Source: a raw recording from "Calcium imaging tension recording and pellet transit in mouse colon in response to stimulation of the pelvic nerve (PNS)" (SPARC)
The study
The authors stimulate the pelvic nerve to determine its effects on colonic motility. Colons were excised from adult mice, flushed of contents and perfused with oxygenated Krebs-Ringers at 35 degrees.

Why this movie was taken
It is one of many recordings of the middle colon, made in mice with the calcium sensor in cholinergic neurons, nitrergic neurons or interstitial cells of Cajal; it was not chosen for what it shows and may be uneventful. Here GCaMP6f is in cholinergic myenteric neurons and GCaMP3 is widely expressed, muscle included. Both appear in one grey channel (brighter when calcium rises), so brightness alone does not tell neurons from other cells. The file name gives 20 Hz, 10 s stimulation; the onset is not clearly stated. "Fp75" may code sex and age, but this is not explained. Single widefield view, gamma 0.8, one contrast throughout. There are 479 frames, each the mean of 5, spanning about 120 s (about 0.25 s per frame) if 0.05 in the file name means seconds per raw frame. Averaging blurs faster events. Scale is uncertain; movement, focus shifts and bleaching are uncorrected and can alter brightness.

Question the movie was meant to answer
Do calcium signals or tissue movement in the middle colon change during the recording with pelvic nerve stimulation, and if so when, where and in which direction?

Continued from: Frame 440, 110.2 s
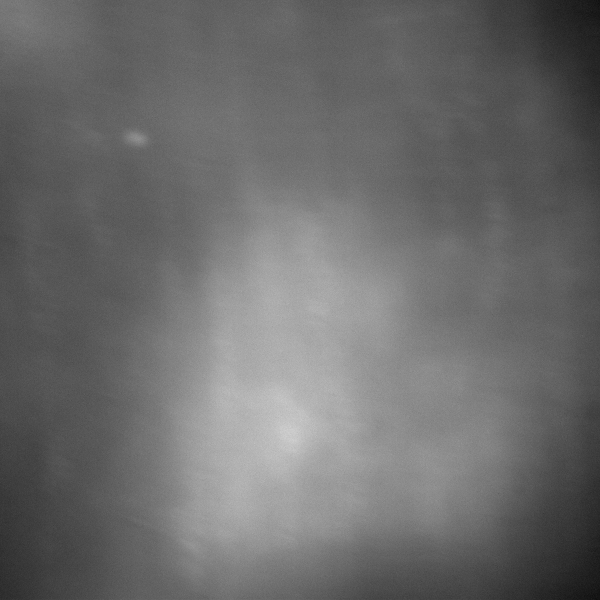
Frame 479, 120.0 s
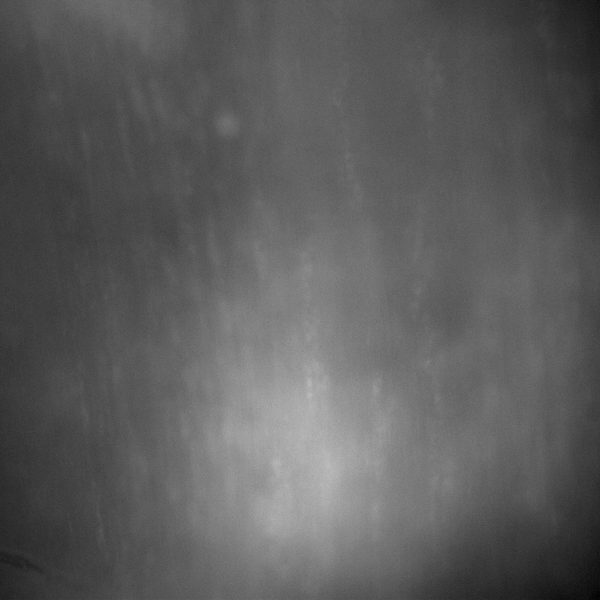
The colon wall brakes, turns back along the gut and nearly settles, as muscle calcium falls and the pull from adjacent colon probably eases. The small bright spot seen at 110.2 s slides quickly until 112 s, slows, turns near 115 s and drifts back. It is sharpest near 116.7 s, when the plexus is unresolved, and blurs when ganglion neurons return at 118.5 s, so it lies at another depth, perhaps the serosal surface, while moving with the wall.

Fine fibres crossing the ganglion axis at 113.5 s are probably longitudinal muscle. The summed signal loses about a fifth by 120 s, over most of the field, and the second-by-second pulses are gone. The glow dims while holding its place, consistent with relaxation. By 120 s streaks parallel to softer neurons suggest quiet phasic firing of circular muscle, or focus has passed deeper.

Across the recording, a quiet spell with bursts every six seconds gives way to a pull from 31–33 s, plexus-wide firing near 41 s, and widespread muscle calcium with shortening from 45 to 53 s, then relaxation by about 67 s. A shorter pulsing contraction follows from 104 s. The first sequence is probably evoked by the pelvic nerve, though the onset is unmarked.

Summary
In other work, pelvic nerve fibres excite some myenteric neurons, whose cholinergic motor neurons raise muscle calcium and contract the colon, while nitrergic neurons relax it and interstitial cells of Cajal pace and relay activity. Here, until about 30 s, streaks parallel to the ganglia flash about every six seconds as the wall sways. This is probably pacemaker-driven circular muscle activity, while neurons fire singly. From 31–33 s the wall is carried some four fifths of the field along the gut and returns by 41.7 s, while signal rises across the field. Near 41 s almost all ganglia brighten together. From 44.9 s muscle calcium rises everywhere, the gut shortens locally by about a fifth and stays shifted along the circular muscle axis until 53 s. Signal and position along that axis recover by about 67 s, leaving a sideways offset. Brief bursts return from 75 s, with a field-wide twitch at 84.6 s. Bending follows near 89–92 s, and a second contraction pulses about once a second from 104 to 109 s before settling by 120 s.

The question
Yes, both change. Movement begins at 31–33 s, first along the gut, then obliquely, with longitudinal shortening at 45–53 s. It recurs around 85–92 and 104–115 s. Ganglion cells stand out three to four times more than at rest near 41.4 s, and have returned to their earlier contrast by 59–60 s. Whole-field signal peaks near 38.5 s, averages about three quarters above rest at 45–53 s, and returns to rest by 68 s. Wall shape, depth and light distort the glow but do not readily explain field-wide rises. Three other recordings with the same sensors show the same order: movement at 31–37 s, plexus brightening at 42–43 s, field peak at 47–50 s. One recording with sensor only in nitrergic neurons moves without a field-wide rise, which points to muscle. This repeatable timing makes a pelvic nerve response likely, with onset probably near 30 s. That remains an inference, because no onset is marked and there is no unstimulated control. In other work the same stimulation evokes a neurogenic contraction of mouse colon (PMC11937701). The second contraction may be spontaneous.

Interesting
1. The wall is carried along the gut with nearly constant spacing (36.9–37.7 s), then shortens locally by about a fifth (45–48 s). Adjacent colon, or longitudinal muscle, may pull before local circular muscle contracts. The sequence is clear, the puller a guess. Wider-field diameter mapping with tension at both ends would test it.

2. Plexus firing near 41 s precedes the main muscle calcium jump at 44.9 s by several seconds, although an earlier muscle rise peaks at 38.5 s. Inhibitory neurons may hold circular muscle back at first. The order is fairly certain, the mechanism speculative. Marked stimuli with hexamethonium, or nitric oxide and purine block, would test it.

3. Muscle calcium pulses across the whole field every 0.75–1 s during both contractions, against one burst per six seconds at rest. Neural drive may switch muscle from slow pacing to fast spiking. The pulses are clear, but averaging may alias a faster rhythm near 2 Hz. Unaveraged frames, tetrodotoxin and L-type channel block would help.

